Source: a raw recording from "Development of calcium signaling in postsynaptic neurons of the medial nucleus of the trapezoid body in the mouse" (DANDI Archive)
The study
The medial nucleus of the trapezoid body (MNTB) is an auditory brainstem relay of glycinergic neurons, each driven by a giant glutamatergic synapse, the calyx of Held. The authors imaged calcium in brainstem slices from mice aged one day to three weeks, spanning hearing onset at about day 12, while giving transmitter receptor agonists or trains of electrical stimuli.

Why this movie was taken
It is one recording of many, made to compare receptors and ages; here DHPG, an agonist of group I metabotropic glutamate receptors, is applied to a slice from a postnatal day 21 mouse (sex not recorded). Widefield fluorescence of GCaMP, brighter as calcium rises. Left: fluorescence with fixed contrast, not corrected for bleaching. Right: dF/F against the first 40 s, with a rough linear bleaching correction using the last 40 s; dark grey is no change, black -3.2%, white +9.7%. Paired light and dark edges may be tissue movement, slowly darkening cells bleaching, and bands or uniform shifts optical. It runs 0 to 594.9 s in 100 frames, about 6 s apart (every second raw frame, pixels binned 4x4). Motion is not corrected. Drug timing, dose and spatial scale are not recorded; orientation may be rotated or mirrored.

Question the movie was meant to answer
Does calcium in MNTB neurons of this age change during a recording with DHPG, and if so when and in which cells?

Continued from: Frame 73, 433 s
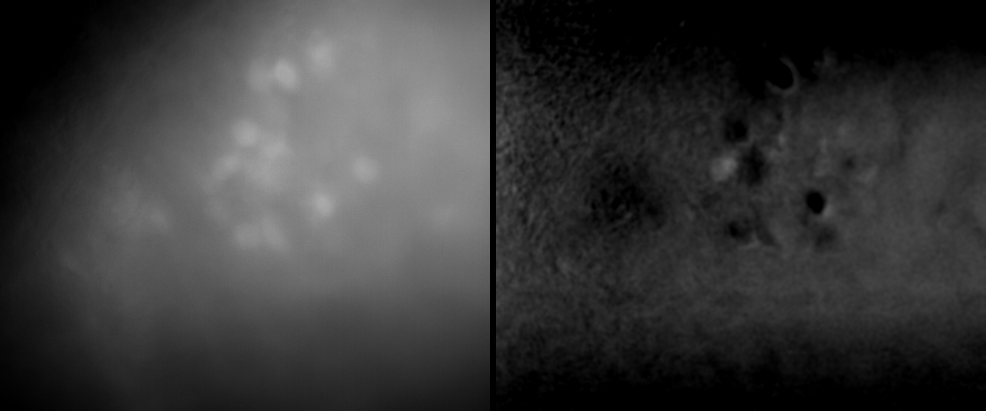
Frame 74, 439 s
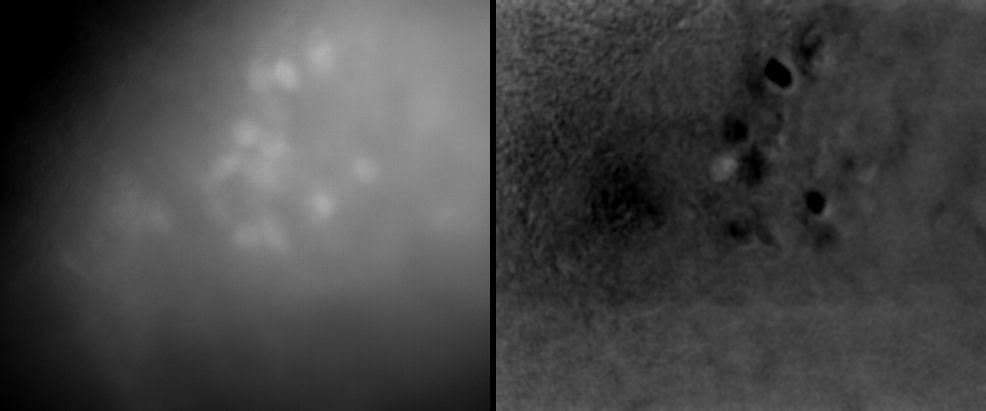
The responding MNTB neuron still holds its calcium above rest at 439 s, about 65 s after its climb gathered speed. Its soma on the outer side of the central cluster keeps nearly the same contrast with adjoining cells as at 433 s, even though the tissue around it dims slightly in dF/F. It shows neither a further step nor a clear decay. Entry or store release therefore probably still matches extrusion, although a steady focus change in this one cell would look the same.

The edge darkening reverses within one frame, again leaving a straight boundary across cell-free tissue, so it is optical. With the uppermost neurons readable again, the brightest soma is still far below baseline and its upper neighbour keeps its mixed edges; neither holds a lasting response, though a brief one at 433 s could have been missed. The rest of the cluster, the lower pair and the lower bright soma are also unchanged. The elevation has not spread, so it looks like one cell's behaviour rather than a shared group I mGluR response.

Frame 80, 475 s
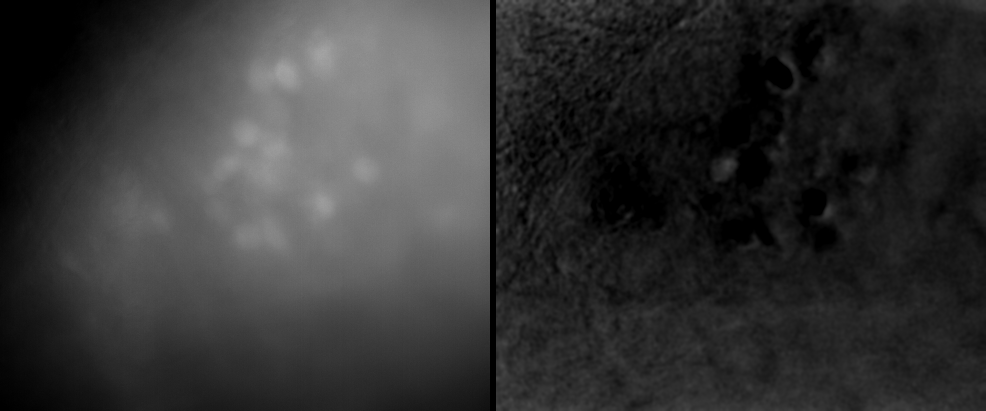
The responding MNTB neuron keeps its calcium raised through 475 s, about 100 s after its climb gathered speed, but part of the gain slips away. Its lead over the adjoining tissue falls smoothly by about 15% from 439 to 475 s. The fall starts before the field dims or the slice moves, so partial calcium clearance, or entry that no longer fully matches extrusion, is possible. Against more distant tissue the lead hardly changes, however, so uneven background fading could also produce it. No oscillation is visible.

The field-wide fall is slight until 457 s and steepens from 463 to 475 s. It includes cell-poor tissue and the lower margin, and raw fluorescence dims too. The slice also shifts from about 457 s, in the same direction as at 312 s, so a mechanical and optical disturbance is likelier than neurons lowering their calcium together. The dark patches over the central cluster and the lower pair appear to spread partly because more tissue reaches the display's floor. No second soma clearly rises, although small responses in those darkened cells would now be hidden.

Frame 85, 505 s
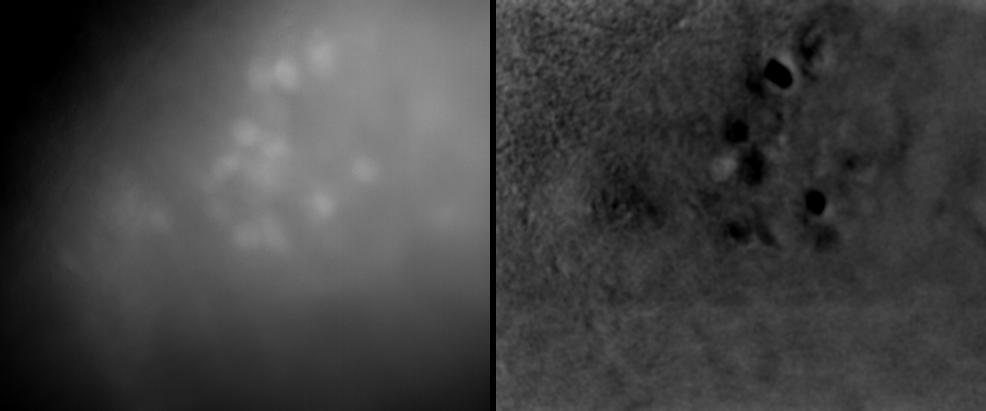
The responding MNTB neuron stays above its neighbours through 505 s, more than two minutes after its climb gathered speed. Its lead over the adjoining tissue has stopped shrinking and holds nearly level from 475 to 505 s, so entry or store release again seems to balance extrusion at a slightly lower level. The slice slides part of the way back between 487 and 499 s while this lead hardly changes, which argues against a focus or movement origin for the cell's gain.

The recovery of the field begins after 481 s, pauses at 493 s and is clearest by 499 s. It includes cell-poor tissue and the lower margin and accompanies the return movement, so it is a shared optical change. As the central cluster and lower pair lift off the display's floor, they reappear as separate dark somata, so no lasting response was hidden there.

The brightest soma stays dark, but the light rim on its upper edge, near the uppermost neuron, broadens into a patch. The lower bright soma shows no matching change, so a shift of the whole slice does not explain it. A local displacement or a deeper, overlapping cell gaining calcium are both possible. A group I mGluR response shared across cells remains unsupported.

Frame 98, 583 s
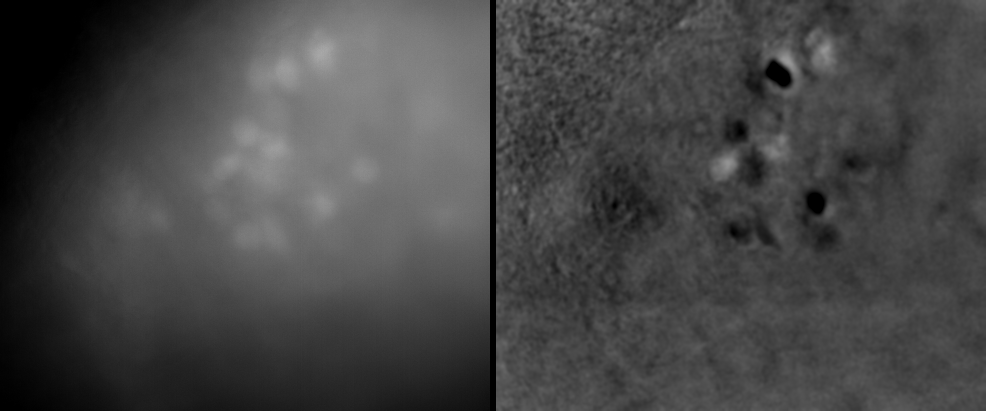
Calcium now appears to rise in more than one MNTB neuron, and nearly together. The uppermost neuron, beside the brightest soma, turns upward at about 541 s, is a light patch by 559 s and climbs to 583 s, gaining about 2.6% over local tissue; in raw fluorescence it now outshines its neighbour. A soma in the central cluster, creeping upward since about 505 s, accelerates after about 547 s, and the earlier responder leaves its plateau at about the same time to climb again.

Three cells turning upward within roughly 15 s weakens my single-cell reading and suggests a shared trigger, such as a common drive, a bath change or accumulating stress. The build-up over tens of seconds, without visible oscillation, would suit mGluR-driven store release or sustained calcium entry in a subset of neurons. Spontaneous activity or failing calcium control remain possible, since drug timing is unknown.

The slice hardly moves during these gains, which fill the somata. The light patch at the brightest soma's upper edge grew mainly before 541 s and then levels off, so it does not explain the uppermost neuron's rise. The lower pair and lower bright soma do not join in. The edge bands at 571 s are gone by 583 s, while the gains outlast them.

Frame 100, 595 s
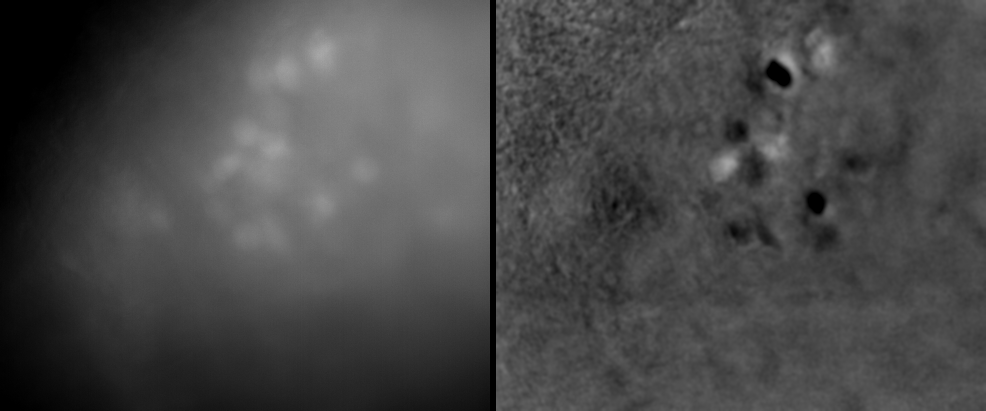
The three MNTB neurons with raised calcium keep it raised to the end of the recording at 595 s. The earlier responder and its partner in the central cluster brighten further in dF/F, while the uppermost neuron levels off. Their neighbours, including the lower pair and the two darkest somata, barely change. None of the three oscillates visibly or returns to its starting level, so calcium entry or store release probably still matches or slightly exceeds extrusion in these cells.

The answer to the question is therefore limited: calcium probably rises late in a minority of the resolved neurons, clearly from about 373 s in one and from about 541 to 553 s in two more, when the first climbed again. The pattern of one early cell and a nearly shared late upturn could reflect uneven group I mGluR signalling or drug access, but also spontaneous activity, light stress or failing calcium control. In acute neonatal cortical slices, calcium-overloaded neurons grow more numerous with time (PMC11232372). The uppermost neuron's patch is uneven, but its soma brightens as a whole in raw fluorescence without slice movement, so drift is at most a minor part. Without drug timing or a washout, the rises cannot be assigned to DHPG.

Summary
MNTB principal neurons relay auditory timing: a calyx of Held excites each one with glutamate, calcium enters as it spikes, and pumps and exchangers clear it. In other neurons, group I mGluRs can add calcium through Gq, IP3 and store release, or through depolarisation. Here no neuron shows a convincing rise before about 373 s. The brightest somata sink below baseline, probably mainly by bleaching, while the slice shifts slightly, notably at 306 to 318 s and 457 to 469 s, with a partial return by 499 s.

One soma beside the central cluster creeps up after 312 s, climbs most steeply between 379 and 397 s, and plateaus about 2.3% above its starting level relative to local tissue by 415 s. Its lead over adjoining tissue slips by about 15-20% between 433 and 475 s, then holds. From about 541 to 553 s it climbs again, nearly together with a second cluster soma and the uppermost neuron. All three remain raised at 595 s, without visible oscillation. Most other resolved somata, including the lower pair, do not join. Field-wide swings and straight edge bands are optical.

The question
The movie answers this partly. Calcium probably changes late, in a minority of cells. The first responder is the strongest case: it fills a soma, appears in raw fluorescence, and does not follow the slice's movements. The second cluster soma and the uppermost neuron rise by 583 s while the slice is nearly still; the uppermost patch is uneven but its whole soma brightens. A light patch at the brightest soma's upper edge grows between about 463 and 541 s and remains ambiguous. The other resolved somata show no convincing rise, although bleaching, movement and bands could hide small or brief ones. A field dip near two minutes also occurs in an NMDA recording from the same animal and may mark a solution change. If so, the clear rise came about four minutes later, slow for direct store release: DHPG acts rapidly on dissociated hippocampal somata (PMC3197673). Without drug timing, a vehicle control or washout, I cannot say whether DHPG caused these rises.

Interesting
1. The first responder adjoins cluster somata that stay dark, and leads two other cells by over two minutes, yet all three turn upward within about 15 s near the end. Isolated, lasting rises at differing times also appear in other DHPG slices at days 14 and 21. Receptor or store content may vary between cells, with a later shared trigger such as a bath change, common drive or accumulating light stress. I have moderate confidence in the timing, low in its cause. Repeated timed DHPG with mGluR1 and mGluR5 blockers, against a vehicle run of equal illumination, would test it.

2. The first responder's calcium climbs slowly, stays raised for about 200 s and then rises again. In cortical neurons DHPG gives a rapid peak, then a sustained phase that needs store-operated entry (PMC5735122); this cell lacks the rapid peak. Sustained entry, leaky stores or failing extrusion could do this, and calcium-overloaded neurons accumulate in acute neonatal cortical slices (PMC11232372). I have moderate confidence in the plateau. Store depletion, calcium-free solution and patch recording, with a viability dye, would separate these; 6 s sampling may miss fast oscillations.

3. The initially brightest soma loses its lead and ends dimmer than the uppermost neuron, while light spreads at its upper edge without matching movement in the lower bright soma. Bleaching plus local displacement is likeliest, but falling high resting calcium, or a deeper neighbour gaining calcium, is possible. I have low confidence in a biological cause. Focal stacks and ratiometric or lifetime calcium imaging at reduced light would distinguish them.

